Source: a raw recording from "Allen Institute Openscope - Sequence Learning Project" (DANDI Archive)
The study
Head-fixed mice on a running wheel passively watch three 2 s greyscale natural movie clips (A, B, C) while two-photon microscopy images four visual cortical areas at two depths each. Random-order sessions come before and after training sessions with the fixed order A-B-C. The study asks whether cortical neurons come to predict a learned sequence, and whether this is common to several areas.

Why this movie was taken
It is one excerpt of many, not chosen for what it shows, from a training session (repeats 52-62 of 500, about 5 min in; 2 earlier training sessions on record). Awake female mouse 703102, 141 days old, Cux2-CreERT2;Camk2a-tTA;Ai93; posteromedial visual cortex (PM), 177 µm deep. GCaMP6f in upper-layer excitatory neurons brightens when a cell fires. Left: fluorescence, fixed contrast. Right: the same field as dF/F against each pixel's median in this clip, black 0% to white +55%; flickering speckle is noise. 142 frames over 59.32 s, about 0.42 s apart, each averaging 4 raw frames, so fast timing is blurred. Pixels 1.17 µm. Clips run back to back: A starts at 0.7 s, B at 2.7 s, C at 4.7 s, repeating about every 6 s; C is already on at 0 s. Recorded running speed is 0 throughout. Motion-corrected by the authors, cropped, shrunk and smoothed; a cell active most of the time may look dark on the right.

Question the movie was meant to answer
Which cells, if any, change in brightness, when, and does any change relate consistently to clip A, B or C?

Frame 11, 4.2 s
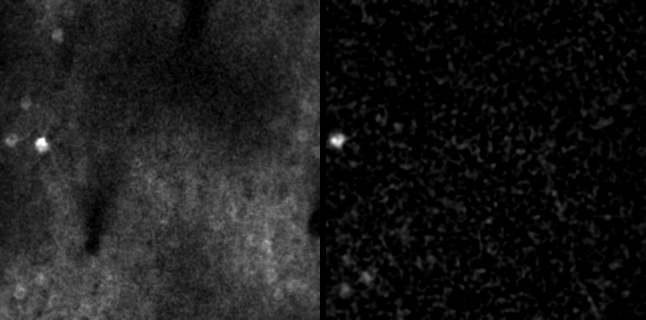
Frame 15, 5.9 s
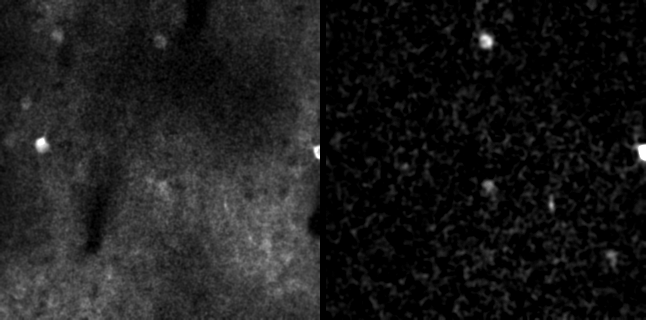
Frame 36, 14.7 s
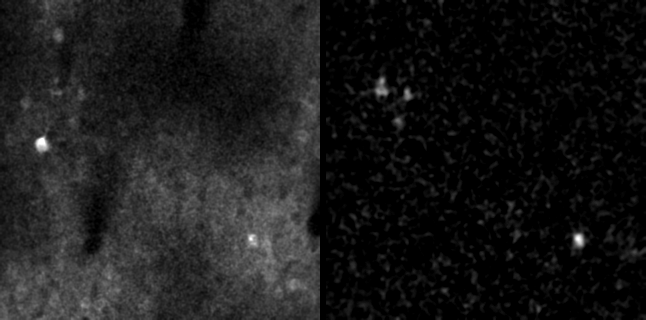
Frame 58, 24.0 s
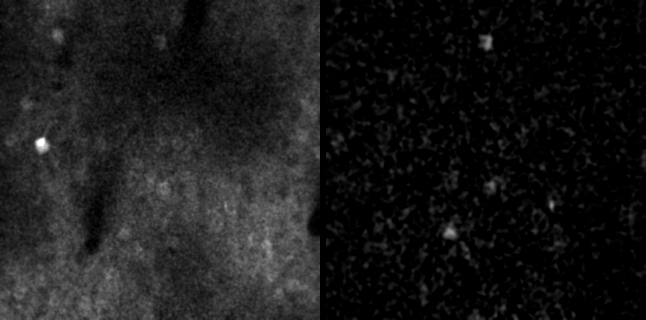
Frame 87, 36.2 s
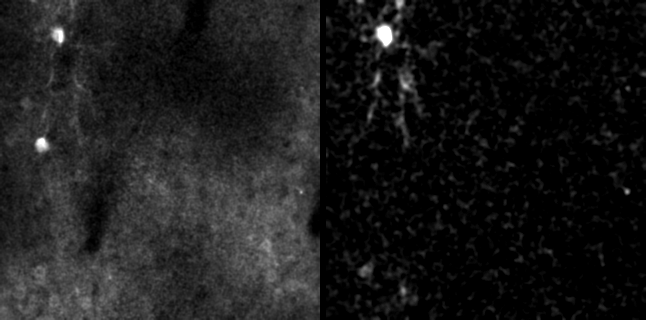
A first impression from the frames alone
Two small neighbouring calcium sites keep clip phases different from the soma beside them. Seen: a compact spot, narrower than the somata, lights at 3.4, 15.1 and 57.2 s, each about 0.4-0.7 s into B and before the adjacent upper B soma peaks at 1.5-1.8 s. A second, elongated spot lights at 5.9 and 23.6-24.0 s, about 0.9-1.3 s into C, and joins the first at 57.2 s. The two are resolved as separate points at 57.2 s, and neither matches the soma outline seen at 28.6, 40.4 and 52.2 s. The notes do not describe them. Known from other work: dendritic branches and spines can carry local calcium signals, and boutons of passing axons are also labelled in such lines. Inference: these are local dendritic inputs to the B soma, processes of other cells, or tips of out-of-plane somata. If they belong to the B cell, its dendrite would receive C-timed input that does not make the soma fire. Identity is unproven, and the match rests on few passes.

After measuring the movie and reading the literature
Two extra calcium spots beside one cell
Two small spots beside a nerve cell in a mouse's visual cortex flash at other times than that cell in one minute of recording, but only one keeps time with the film, and what either spot belongs to could not be settled.

The identity of the two spots cannot be tested with these data, and one of my own tests failed. I had taken a dark ring at S1 two days later for a second cell body. The detector lands on none of 66 known active sources, so it does not identify active somata. A soma template that does separate known cells from background, though weakly, shows no clear soma at S1 in the main or +2 d images and a borderline value at +7 d.

What is seen is simpler. In this PM field an upper-layer cell fires late in clip B, and two spots at its margin flash at other times. S1, on the right, passes 3.4 sd in 6 of 10 B passes, 0.4-0.8 s into the clip and before the soma does; a seventh pass is within noise. Shuffling phase pass by pass gives p = 0.0007, uncorrected for choosing the spot. It fires on two passes when the soma is silent and misses two when the soma is strong, so it is not bleed-through. Its mean footprint is near-round, 7-8 um, but 5.4 um across in one frame. The edge of an out-of-plane soma and a process of another cell are both plausible, at about 50% and 40%.

S2, on the left, is a vertical streak 3.7 by 9.3 um. It has three events: 2 of 9 complete C passes and 1 of 10 B passes, with no significant phase (p = 0.49). The claim that it "keeps" a C phase fails. It is most plausibly a short piece of dendrite or axon; similar narrow transients occur elsewhere in this field and on other days, many on arbors of bright cells.

Ownership by the upper B cell is unproven and not excluded. The visible process above that soma lights on soma events, and S2's extension does not measurably do so, but its own signal there is as noisy. A mirror comparison favoured extra signal at S2; its profile looks like the soma's own edge.

Repeats are 0 of 2 same-field sessions. The first is uninformative because the pair is invisible there. In the second, S1 is absent on 3 of 3 B presentations, and S2 has one faint last-frame spot that 14% of random regions match.

Smoothing and frame averaging widen the spots and blur timing but cannot make two fixed, separate sources; the one-minute excerpt is why S2 has only three events. The nearest opened paper, PMC6821494, established soma-dendrite continuity and found independent L2/3 dendrite activity rare. Without continuity, nothing here is new. A z-stack and all 500 repeats would be needed.

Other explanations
1. S1 is a dendrite crossing or bouton group of another cell (about 40%). For: compact in frames 37, 95 and 137 (minor axis 5.4-6.2 um), and no second soma demonstrated. Against: minor axis above 5 um in 5 of 5 single-frame fits; up to 9.0 in frame 23.
2. One or both belong to the upper B cell as local dendritic input (about 10%). For: they abut it. The soma-event signal at S2 exceeds its left-right mirror (0.293 +/- 0.014 vs 0.108 +/- 0.021 of core). Against: that profile is a smooth soma edge with no peak at S2. Undecided: S2's extension outside the soma gives 62 +/- 38 units on soma events, its mirror 120 +/- 50, the visible process 361 +/- 26, but S2's own events there are 254 +/- 97, so the test cannot exclude ownership.
3. S2 is a grazed soma edge (about 15%). Against: its 3.7 um width.
4. Soma bleed-through, motion or noise (under 3%) for the strong events. Against: strong events when the soma is silent, fixed positions, different shapes in one frame.

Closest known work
Nearest: PMC6821494 (opened): motor-cortex dendrites imaged with their soma. Independent activity in L2/3 dendrite segments was rare (0.037 above false-positive rate) but about 0.32 in spines, with task-related compartments. Same: local sites compared with a soma. Differs: continuity with the soma was established; other area, task. Nothing is left as new here, because continuity is unproven.
PMC10192216 (opened): OpenScope data in the same Cux2 line; dendrites vertically traverse planes, and finding the exact plane across days is very challenging.
PMC6664352 (opened): review of soma, axon and dendrite calcium signals and the difficulty of inference from one compartment.
PMC5823956 (abstract only): out-of-focus light from neuropil and other cells can contaminate an ROI.
PMC6974354 (abstract only): strong soma-dendrite coupling in V1 layer 5.

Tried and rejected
Second-soma evidence from the +2 d ring: withdrawn after its control found 0 of 66 active sources; soma template weak and mostly negative at S1. Soma bleed-through: rejected by regression. Motion streak: rejected by differing shapes in frame 137. Whether soma spikes invade S2: mirror comparison positive, profile without a local peak, outside-soma comparison too noisy; undecided. Recurrence of S2 at +7 d: one faint frame, 14% of random regions match. First registration script failed on a library option, redone.

